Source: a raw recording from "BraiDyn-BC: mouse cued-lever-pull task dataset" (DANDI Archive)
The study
25 mice were trained over 15 sessions to pull a lever with the right forelimb within 1 s of a tone and hold it for water, during wide-field cortical imaging. The collection asks how cortex-wide activity relates to movement and to behavioural change during learning.

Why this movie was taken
One of many sessions, not chosen for its content. Awake, head-fixed male VGluT1-Cre::Ai162 mouse, training day 11 (79 of 155 trials rewarded). GCaMP6s in excitatory neurons reports population calcium, not single cells, through intact skull. Olfactory bulbs top, visual cortex bottom, left hemisphere left. Left panel: blue-excited fluorescence. Right: blue minus violet dF/F (blood flow reduced, some remains on vessels), against each pixel's 25th percentile, -3.2% (black) to +20.6% (white). 199 frames, 0 to 59.4 s, each averaging 9 raw frames (about 0.3 s); scale not recorded. Tones: 3.8, 37.3 s (pull too short, no water); 11.2, 20.3, 29.1, 42.8 s (successful). Water: 11.8, 20.9, 29.6, 43.4 s. Main pulls: 4.1-5.1, 11.4-15.4, 20.5-23.9, 29.3-32.6, 37.6-38.0, 43.0-46.2, 51.2-51.7, 56.3-57.2 s. Licks: 4.2-4.4, 11.4-14.9, 20.6-24.4, 29.2-31.8, 43.1-46.2, 56.4-56.9 s.

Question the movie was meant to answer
Does activity across dorsal cortex change around tones, pulls, licking and water, and if so where and when?

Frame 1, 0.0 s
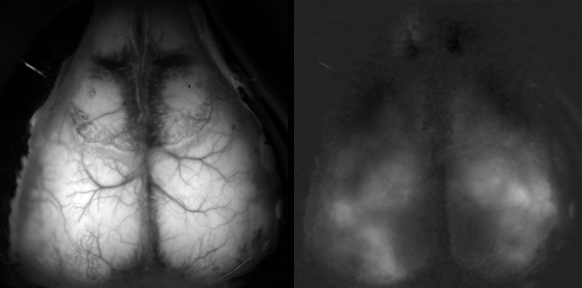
Through the intact skull we see both hemispheres of an awake mouse's dorsal cortex, from frontal motor areas behind the olfactory bulbs, through somatosensory cortex, to visual cortex at the back. The excitatory neurons carry GCaMP6s. When they fire, calcium enters and the indicator brightens, then fades over roughly a second, so each patch reports the summed activity of many cell bodies and their processes. Surface vessels feed this tissue and absorb light, which is why they look dark in the raw fluorescence. In this task, sound should reach auditory cortex at the lateral edge, motor cortex should help drive the right forelimb (mainly from the left hemisphere), and limb and mouth feedback should return to somatosensory cortex. The movie tests whether tone, pull, lick and water recruit these areas in sequence or together.

Now, nearly 4 s before the first tone and with no logged pull or lick, the cortex is already active. Calcium is raised on both sides in parietal and posterior somatosensory territory and in lateral and posterior bands around visual cortex. The strongest point is in right lateral somatosensory cortex (about 13% dF/F), whereas posterior visual cortex is brighter on the left; medial visual cortex stays quieter and frontolateral cortex sits near baseline. The body-load sensor averages only 0.2 of its session mean over these first 2 s, so a sustained posture shift is unlikely. Whisking, a brief twitch, the tail of an earlier event or a change of internal state could explain the activity.

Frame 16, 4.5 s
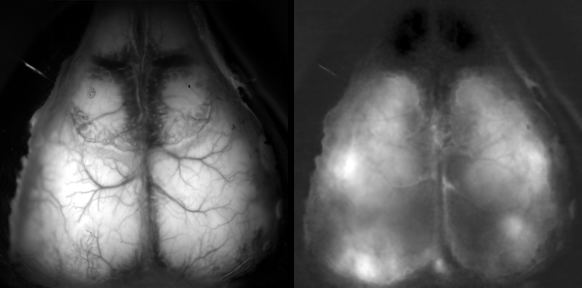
The mouse has answered the tone, and excitatory neurons across most of dorsal cortex have become active together. The earlier parietal activity largely faded by 0.6 s, with no logged tone or pull, which fits a spontaneous event. Smaller patches then waxed and waned in lateral and posterior cortex, with a modest frontal rise on both sides at 2.4 s. At 3.6 s, just before the tone, frontal and somatosensory cortex were fairly quiet but left posterior visual cortex was already at about 7% dF/F. By 4.5 s, after the tone at 3.8 s and during the pull, calcium is high in frontal motor and somatosensory cortex of both hemispheres. It peaks in left lateral somatosensory territory and left posterior visual territory, while medial visual cortex rises less.

Motor commands, limb and mouth feedback and arousal probably all contribute, and the posterior visual part builds on activity that preceded the tone. The left bias could reflect the right forelimb, but the somatosensory peak is not clearly in the forelimb area and the right side is strongly active too. Tone, pull and the brief licking lie too close together to separate here. Water cannot be the cause, because none was given. The bright vessel lines are probably residual blood-flow or motion signal.

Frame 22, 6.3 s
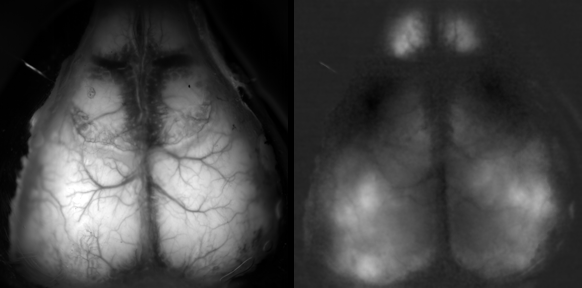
The movement-related activity peaks and then ends, and excitatory activity shifts from frontal to posterior cortex. Frontal motor and lateral somatosensory calcium climbs until 4.8-5.1 s, still strongest on the left, then falls as the pull ends at 5.1 s. GCaMP6s decay makes the firing look longer than it was. By 6.3 s anterolateral frontal cortex is below baseline on both sides, while posterior somatosensory and parietal patches stay active, now further back than the lateral peak. Left posterior visual territory also remains raised. This resembles the 0 s pattern, so it is probably a recurring behavioural or internal state, perhaps whisking, rather than a response to the missing water.

The olfactory bulbs follow a different course: dark through most of the first 4.5 s, including well before the pull, they start to brighten from about 4.8 s, before lever release, and are strongly bright by 6.0 s. Mitral and tufted cells express VGluT1, so a change in sniffing could do this, though residual blood signal might contribute. The bright vessel lines largely fade by 5.4 s, favouring movement as a contributor.

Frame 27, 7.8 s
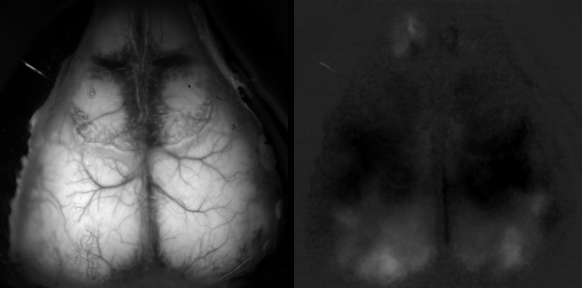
Apart from one brief lever deflection logged at 6.6 s, no tone, pull or lick occurs, and excitatory activity subsides from front to back as the cortex probably leaves its movement-engaged state. The deflection produces no visible frontal or somatosensory rise, so a lever contact alone does not engage the network; body load is also low (0.4 of the session mean). The below-baseline zone starts in anterolateral frontal cortex, reaches lateral somatosensory cortex by 7.5 s and covers much of somatosensory cortex on both sides by 7.8 s, deepest on the right. The parietal patches shrink until only weak remnants are left. Posterior visual territory holds out longest, with patches still active on both sides, stronger on the left.

Quieter firing and GCaMP6s decay would both lower the signal. The darkest areas need not be inhibited: the baseline is only each pixel's 25th percentile, and uncorrected blood inflow, which typically lags activity by a second or two, could deepen the dip.

The olfactory bulbs stay bright until 7.5 s, then lose most of their signal within one frame. That is fast for GCaMP6s decay alone, so motion or blood signal may contribute more than I suggested earlier.

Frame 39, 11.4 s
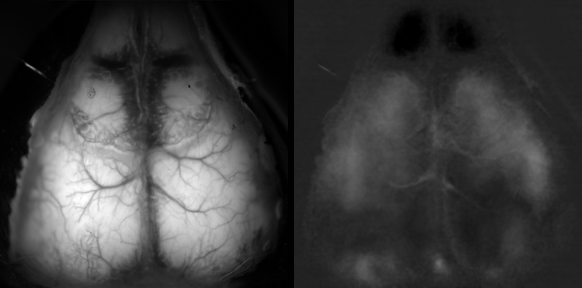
The tone at 11.2 s and the start of the pull and licking at 11.4 s bring excitatory neurons in frontal motor and lateral somatosensory cortex into activity together on both sides. Parietal and medial visual cortex lag behind, especially on the right. Water arrives only at 11.8 s, so this rise cannot be a response to reward; sound, preparation, movement and arousal remain mixed. Unlike at 4.5 s, there is no clear left bias, which suggests shared or orofacial drive as well as right-forelimb control.

The lateral areas were not silent beforehand. By 8.4 s both had brightened without a logged action; the left faded and partly returned by 10.8 s, while the right persisted. Body load averaged only 0.1 of its session mean from 8 to 10 s, so this is not gross body movement; whisking or mouth movement too small for that sensor, or internally generated activity, could explain it.

Vessel lines brighten almost with pull onset, faster than a typical blood-flow response, so tissue motion probably contributes. The olfactory bulbs have been dark since 8.4 s, so their darkness is not specific to pulling.

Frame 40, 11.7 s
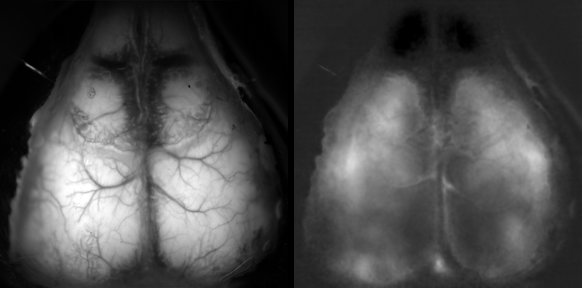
Excitatory neurons across both hemispheres are recruited further as the mouse pulls and licks. Within one frame, calcium climbs steeply in frontal motor and lateral somatosensory cortex, then extends into central somatosensory, right parietal and posterolateral territory. Medial visual cortex rises only modestly, so recruitment is broad but uneven.

The strongest site has moved from the right to the left lateral somatosensory territory, beside a bright left frontal patch. A mild left bias is therefore emerging that was absent at 11.4 s. It repeats the 4.5 s pattern and fits right-forelimb drive or feedback, but the strong right side points to shared mouth, whisker or arousal input as well.

Water at 11.8 s may fall within this frame's averaging window, but most of the rise probably precedes any reward response, because GCaMP6s takes time to brighten. The similarity to the unrewarded trial also favours tone and action as the cause. The brighter midline vessels again suggest residual motion or blood signal.

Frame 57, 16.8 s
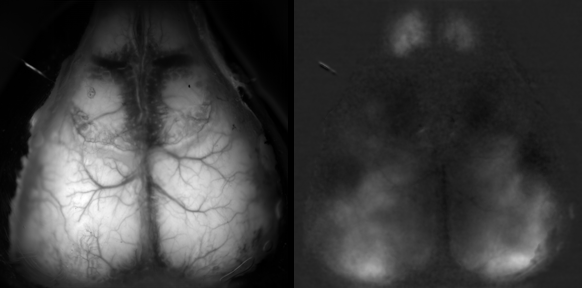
Excitatory activity peaks just after water delivery, then moves back and inward while the mouse holds the lever and licks. At 12.6 s frontal motor and lateral somatosensory cortex are strongly active, with the peak on the left. From 13.5 s these areas weaken, while medial somatosensory patches, probably limb and trunk territory, stay active on both sides. The left bias shrinks and is gone by 15.0 s. Body load is far above its session mean in this phase (2.6 from 14 to 16 s), so whole-body effort, posture or bilateral limb feedback is more likely than right-forelimb drive alone. Drinking may contribute but cannot be separated from the pull. Posterior visual territory meanwhile falls below baseline by 15.0 s, from quieter firing or residual blood signal.

After licking and pulling end (14.9 and 15.4 s), this reverses: by 16.8 s frontal cortex is at or below baseline, the medial patches have nearly faded as body load drops to 0.2, and posterior visual cortex and the olfactory bulbs are bright. A similar shift followed the unrewarded pull, so it probably marks the end of movement rather than the outcome. The midline vessel signal persists at 15.0 s but is gone by 15.9 s, fitting pull-related motion or blood flow.

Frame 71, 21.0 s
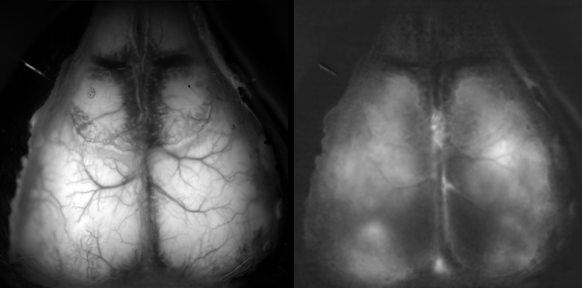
Excitatory neurons pass through a quiet state, an unlogged burst, then renewed recruitment for the pull. By 17.4 s the posterior activity has faded, while frontal and lateral somatosensory cortex are below baseline, deepest on the right. At 18.9-19.5 s, before the tone, calcium rises in lateral and posterolateral somatosensory cortex on both sides, more weakly in frontal cortex, and the olfactory bulbs brighten too. Whisking with sniffing could explain this combination, but neither was reported.

This burst has largely subsided by 20.4 s, so the later rise is a separate event. By 21.0 s, with pulling and licking under way, frontal motor and somatosensory cortex are broadly active, medial visual cortex stays low and the bulbs sit near baseline, not dark as they were at 11.7 s. Water came at 20.9 s, too late to explain most of this rise.

The peak is now in right somatosensory cortex, so the left bias I linked to the right forelimb is not consistent. Midline vessels brighten at 20.4 s, as the pull begins and while cortex is still dim, again pointing to motion or blood signal.

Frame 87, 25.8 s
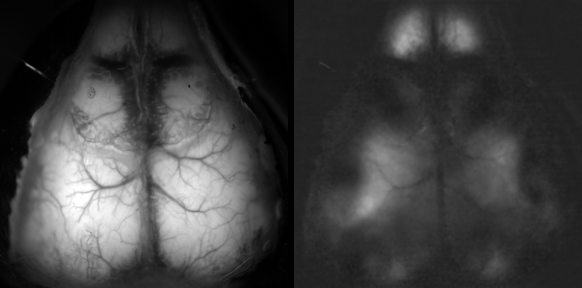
Excitatory activity contracts from a cortex-wide state into paired somatosensory patches while the mouse is still pulling and licking. Frontal motor, lateral somatosensory and left posterior visual cortex are still active at 21.9 s but weaken by 22.5 s. Medial somatosensory patches, probably hindlimb and trunk territory, then stand out, larger on the right. The previous rewarded pull showed the same sequence, and body load is again high (2.7 from 22 to 24 s), so posture or limb feedback remains likely, though drinking overlaps again.

After lever release at 23.9 s, the mouse pulls again briefly at 24.2-24.5 s. Across this second pull, left somatosensory cortex just in front of the medial patch, probably forelimb territory, doubles from about 7% to 15% dF/F by 24.3 s while its right counterpart stays flat, a new rise that GCaMP6s decay cannot explain. Renewed command to the right forelimb, or feedback from it, is the simplest driver. By 25.8 s, with pulls and licks over, both patches have dimmed, the left now peaking at its posterolateral edge, while frontal and lateral cortex are at or below baseline. Posterior visual cortex shows only weak spots.

The olfactory bulbs brighten from 21.9 s, while pulling continues, so their brightening does not mark the end of movement; changed sniffing remains possible.

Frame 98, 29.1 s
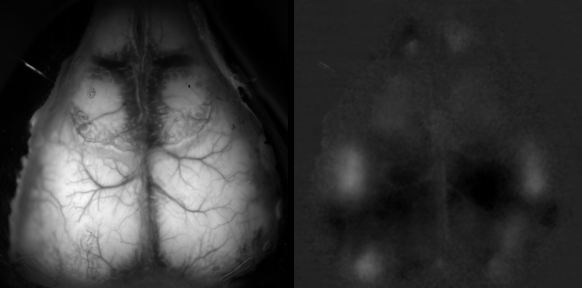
Excitatory cortex returns to a quiet between-trials state, from which two lateral sites reactivate before the next tone. The medial somatosensory patches collapse by 26.4 s, the right one first, and are gone by 27.0 s. Signal below baseline then spreads inward from right lateral somatosensory cortex and is deepest around 27.6-27.9 s. A delayed blood-flow artefact alone fits poorly, because the left patch was brighter yet its dip is shallower, so lower firing on the right probably contributes.

Left lateral somatosensory cortex brightens by 27.6 s, and the right strongly by 28.5 s. Both precede the tone (29.1 s) and logged action, so neither is an auditory or reward response. Similar lateral activity preceded two earlier tones; unlogged whisking or mouth movement remains plausible, but anticipation cannot be excluded. Left posterior visual cortex also stays active from 27.0 s.

At 29.1 s frontal motor cortex is only faintly raised, so broad recruitment has not yet occurred. The olfactory bulbs have mostly faded.

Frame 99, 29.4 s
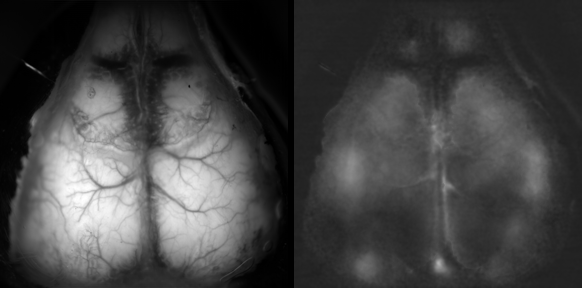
The tone at 29.1 s, first licks and pull onset at 29.3 s bring the excitatory network out of its quiet state. Within one frame, calcium rises by about 4-5% dF/F across frontal motor and central somatosensory cortex on both sides, without a clear left bias. GCaMP6s brightens slowly, so this is probably only the start of the response. Water at 29.6 s is too late to explain most of it, but sound, action and arousal remain inseparable.

The two lateral sites active before the tone also brighten, but by less than frontal cortex (the left by about 2.6%, the right by about 3.7%, extending forward). The frontal rise begins almost from baseline and is as large on both sides, so it looks like new recruitment rather than simple spread from those sites, which weakens anticipatory build-up as an explanation for them. Posterior parietal and most of visual cortex lag, and the deep right-sided dip becomes much shallower.

Midline vessels brighten together with movement onset, again suggesting motion or blood signal. The right olfactory bulb stays raised, so bulb darkening does not accompany every pull onset.

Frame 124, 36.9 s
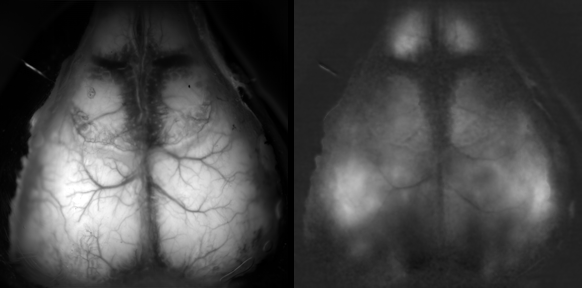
Excitatory activity goes through the full pull sequence, falls silent, then reignites before the next tone. By 30.6 s frontal and somatosensory cortex are broadly active on both sides. By 31.8 s activity has contracted to the paired medial somatosensory patches, as in both earlier rewarded pulls. Licking ends at 31.8 s, yet the right patch is still strong and broad at 33.0 s, so posture or limb feedback fits better than drinking. Both patches fade by 34.5 s after lever release, and much of cortex is below baseline by 35.7 s. This dip is deepest in left posterior cortex, so no one hemisphere always dips most.

At 36.9 s, without logged action, lateral somatosensory cortex is strongly active on both sides, with weaker frontal activity. The olfactory bulbs re-brighten with it, as at 18.9-19.5 s, which strengthens the whisking-with-sniffing idea; anticipation remains possible. Midline vessels stay dark in this burst, so their brightening is probably tied to pulling rather than to cortical activity in general.

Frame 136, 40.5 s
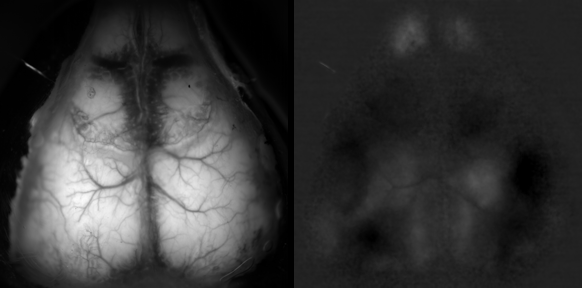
A short pull, with no logged licks or water, moves excitatory activity from lateral somatosensory cortex into the paired medial patches. The lateral burst preceding the tone (37.3 s) is already waning at 37.5 s: the left site has dimmed, while the right keeps a few bright foci. By 38.1 s, just after the 0.4 s pull, the medial patches are strongly and almost equally active on both sides, with only moderate frontal activity. Drinking is therefore not needed to produce them, nor is a long hold; bilateral limb or posture feedback remains the best guess.

Frontal calcium is nearly gone by 38.7-39.3 s, while the patches outlast it and fade by 40.5 s, the right one last. Right lateral cortex then falls deepest below baseline. The left was similarly bright at 36.9 s but dips less, so delayed blood flow alone again explains this poorly.

Midline vessels brighten at about pull onset, supporting the link to pulling. The olfactory bulbs dim only slightly during the pull, rebound by 39.0 s (to their brightest of this stretch on the left) and then fade, so bulb darkening is not a reliable feature of pulling.

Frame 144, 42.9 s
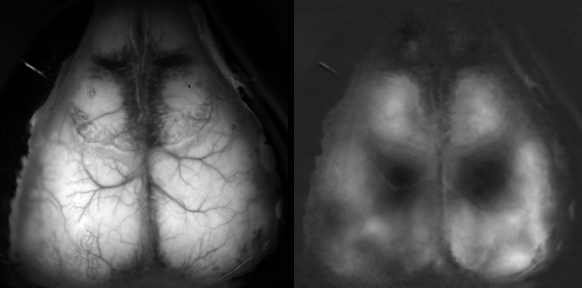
Excitatory cortex is recruited from back to front this time, reversing the usual order at a trial's start. As the medial somatosensory patches fade, paired bands in medial visual or neighbouring retrosplenial cortex rise, peak near 41.4 s and weaken by 42.0 s without a logged action. Right lateral cortex switches from its deepest dip to activity between 40.8 and 41.4 s, so that dip was brief.

By 42.6 s posterior visual and lateral cortex are strongly active, most on the right. The tone (42.8 s) may fall within this averaging window, but GCaMP6s would have little time to respond, and earlier tones produced no such pattern. An unlogged movement or arousal change is likelier; edge signals suggest motion adds to the brightness.

At 42.9 s, around tone and pull onset, frontal motor cortex rises steeply on both sides while the posterior burst already wanes. Medial somatosensory territory stays at or below baseline in this frame, unlike at 29.4 s, when it rose along with frontal cortex at pull onset. Its recruitment can therefore be separated from trial initiation here, though not in every trial. Posterior visual cortex does not always follow frontal cortex.

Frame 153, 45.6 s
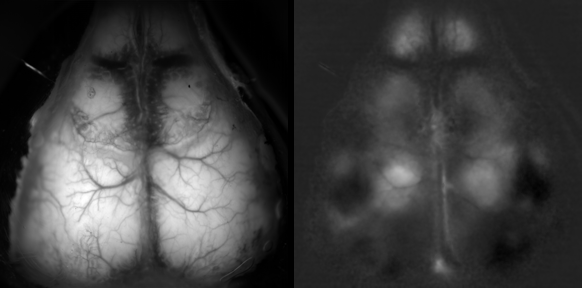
Excitatory activity moves from the posterior burst into the usual pull sequence and ends in paired medial somatosensory patches. By 43.2 s, too early for reward at 43.4 s, the dark medial territory fills in on both sides while frontal cortex stays strong. Posterior visual cortex then flares a second time at 43.5 s, to about 13% dF/F on both sides, doubling on the left within one frame. This flare coincides with the water drop, the pull and licking, so a reward response cannot be separated from movement or arousal, and earlier water drops were not followed by such a focused posterior flare. Frontal and lateral somatosensory calcium is strong and bilateral at 43.8 s, then fades; posterior visual activity has collapsed by 44.4 s.

By 45.6 s, with pulling and licking still under way and body load high (2.0 of the session mean), the medial patches dominate. The left brightens after 45.0 s as frontal signal falls, so it reflects renewed local drive, perhaps limb or posture feedback, rather than slow GCaMP6s decay. It is now the stronger one, so the right is not consistently favoured.

Posterolateral somatosensory cortex falls below baseline mid-movement, the left first, so such dips do not simply mark disengagement. Reduced whisker drive or delayed blood flow could contribute. The frontal midline vessel signal builds until about 45.0 s and weakens before lever release, pointing to slower blood flow as well as motion.

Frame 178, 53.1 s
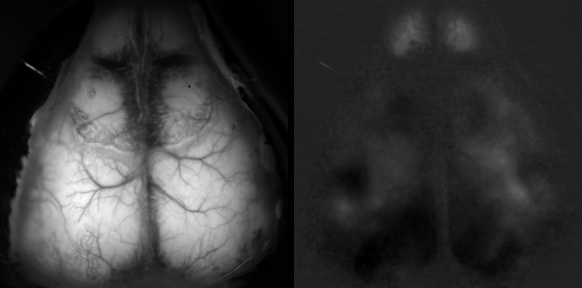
Excitatory cortex responds to lever release and a brief second pull, falls quiet, then generates a pull without a tone. Around release at 46.2 s and a short lever deflection at 46.5 s, left somatosensory cortex just in front of the medial patch, probably forelimb territory, climbs from about 6% to 18% dF/F by 46.5 s, while its right counterpart reaches only 10%. The same left-sided rise accompanied the second pull at 24.2 s, so command to the right forelimb, or feedback from it, is the likeliest driver. By 48.0 s the patches fade, frontal cortex dips and left posterior visual cortex brightens; most areas are quiet by 49.2 s.

At 50.7 s, half a second before the uncued pull (51.2 s), frontal motor cortex is active on both sides while much of somatosensory cortex is below baseline. Frontal recruitment therefore needs no tone, and probably includes motor preparation. Activity has spread through somatosensory cortex by 51.9 s, fitting movement feedback, then shrinks by 53.1 s to mainly right lateral territory.

The midline vessel signal, which weakened before release, rises again at 46.5-46.8 s with the second lever deflection, keeping its tie to pulling.

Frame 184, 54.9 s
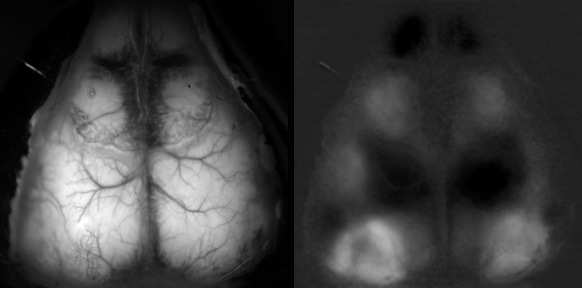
Excitatory cortex splits into opposing territories with no logged tone, pull or lick and little body movement (0.6 of the session mean from 54 s). The weak right-lateral remnant of the uncued pull fades by 54.0 s, and somatosensory cortex falls below baseline, deepest on the right at 54.3-54.6 s. Here the more active side dips more, so delayed blood flow fits alongside reduced firing.

Meanwhile frontal motor cortex hovers about 1% above baseline from 53.4 s and rises clearly only from 54.3 s. Left posterior visual cortex ignites abruptly at 54.3 s around a dark core, first along its medial edge; the ring closes by 54.6 s and the core partly fills by 54.9 s, when the right side joins broadly. Staggered recruitment of neighbouring visual areas or retinotopic zones, or an inward-moving wave, could produce this. An eye movement, arousal change or spontaneous event might trigger it.

The clear frontal rise comes about a second before the next logged lever deflection (55.2 s), much as frontal activity led the pull at 50.7 s, so motor preparation remains possible, though the visual burst starts at the same moment and both could share one arousal change. The olfactory bulbs go from bright to dark without pulling, perhaps as sniffing changes.

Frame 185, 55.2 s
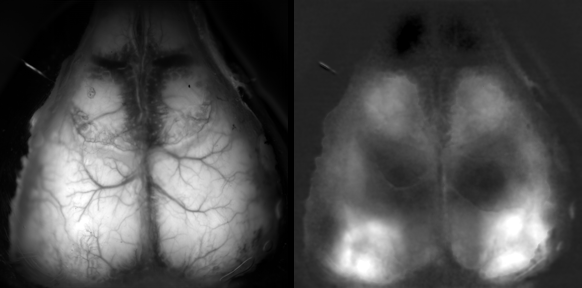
Excitatory neurons in visual cortex now fire strongly on both sides, with no tone, just as a brief lever deflection is logged (55.2 s). The burst began on the left about 0.9 s earlier, so the deflection cannot have started it, though it may have boosted it. The right side, which lagged, catches up within one frame and forms two intense foci, one at its front and one at its back. On the left, the ring's core is largely filled and the peak lies posteriorly. Staggered recruitment followed by bilateral synchrony suggests shared drive, perhaps arousal or an eye or body movement, rather than a wave confined to one hemisphere.

Frontal motor cortex also climbs on both sides, and lateral cortex brightens. The somatosensory dips become much shallower but remain the quietest cortical territory. Such a fast lift fits renewed firing better than slow blood flow alone, though faint vessel and tissue-edge lines suggest motion adds to it. Those lines appear with the lever deflection, so they still fit a link to pulling.

The posterior burst near 42.6 s also came just before lever movement, but two cases cannot establish preparation.

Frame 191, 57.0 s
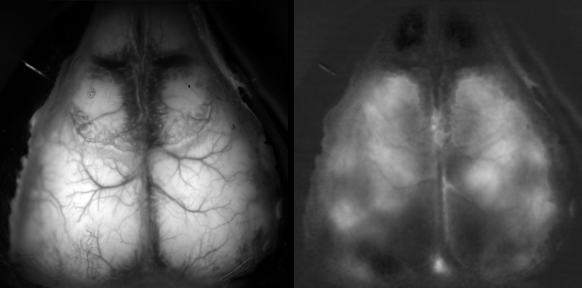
Excitatory activity leaves visual cortex and moves into the sensorimotor network as the mouse touches the lever again and then makes another uncued pull. The bilateral visual burst halves by 55.5 s. That is at the fast end for GCaMP6s, whose half-decay in cortical neurons averages about 0.4-0.5 s (PMC4177405), so firing probably stopped abruptly. Tissue-edge lines fade only partly over the same frame, so motion may have inflated the burst but does not account for its collapse.

A second brief lever deflection is logged at 55.6 s. Before the main pull (56.3 s), paired posterolateral foci sharpen by 56.1 s while somatosensory cortex fills in. With no tone, whisker, paw or body movement is a plausible drive. From 56.4 s, pulling and licking coincide with rising frontal motor and somatosensory calcium on both sides, as the posterolateral foci weaken and left posterior visual cortex dips below baseline.

The right medial somatosensory patch climbs steadily from 55.2 s, before the main pull, to a first peak near 56.7 s, so such patches can join initiation. Being ipsilateral to the pulling limb, it may reflect posture adjustment, and body load is high here (2.3 from 56 s). Water is not needed for this pattern. The midline vessel signal builds after onset, fitting blood flow as well as motion.

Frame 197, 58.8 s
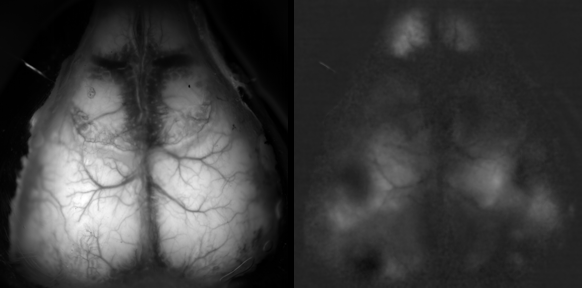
Lever release at 57.2 s moves excitatory activity from frontal motor cortex back into somatosensory and parietal territory, as after earlier pulls. Frontal and anterolateral calcium weakens after 57.6 s and is near baseline by 58.8 s. Meanwhile the medial somatosensory patches brighten and broaden on both sides, peaking at 57.6-57.9 s, and join the posterolateral foci in bands that curve behind dim lateral somatosensory cortex. This growth after pulling and licking have ended is renewed drive, not slow GCaMP6s decay, and fits a posture change or limb feedback. Both hemispheres take part about equally, unlike the left-dominated rises around the brief second pulls at 24.2 and 46.5 s, and no second pull is logged here, so right-forelimb drive alone is an insufficient explanation.

The bands then dim sharply between 58.5 and 58.8 s, and left lateral somatosensory cortex falls below baseline. Quieter firing and delayed blood flow could both contribute.

The olfactory bulbs brighten from dark over about a second, still compatible with changed sniffing. The midline vessel signal largely fades by 57.9 s, following the pull's end.

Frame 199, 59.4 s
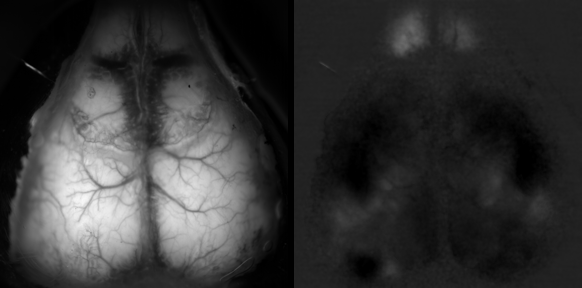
Two seconds after lever release, the excitatory network falls into the quiet state that also followed earlier pulls. The somatosensory and parietal bands fade progressively through 59.1 s, and by 59.4 s only weak remnants mark their lateral edges. GCaMP6s decay after firing stops could explain much of this fading.

Frontolateral and lateral somatosensory cortex instead drop well below baseline on both sides, mostly between 59.1 and 59.4 s. The near-symmetry suggests a shared withdrawal of drive, perhaps as whisker or body movement stops. Delayed blood flow after the pull may deepen it, although so abrupt a step fits slow blood flow alone poorly. The small left posterior visual dip was already present at 58.8 s and deepens over the same frames, so it starts on its own but is then carried along with the wider fall. The olfactory bulbs stay bright, dimming only slightly, so they are not simply following the cortical state.

Over this minute, pulls repeatedly engage frontal and somatosensory cortex with or without tone or water, but strong unlogged events prevent assigning every rise to the task.

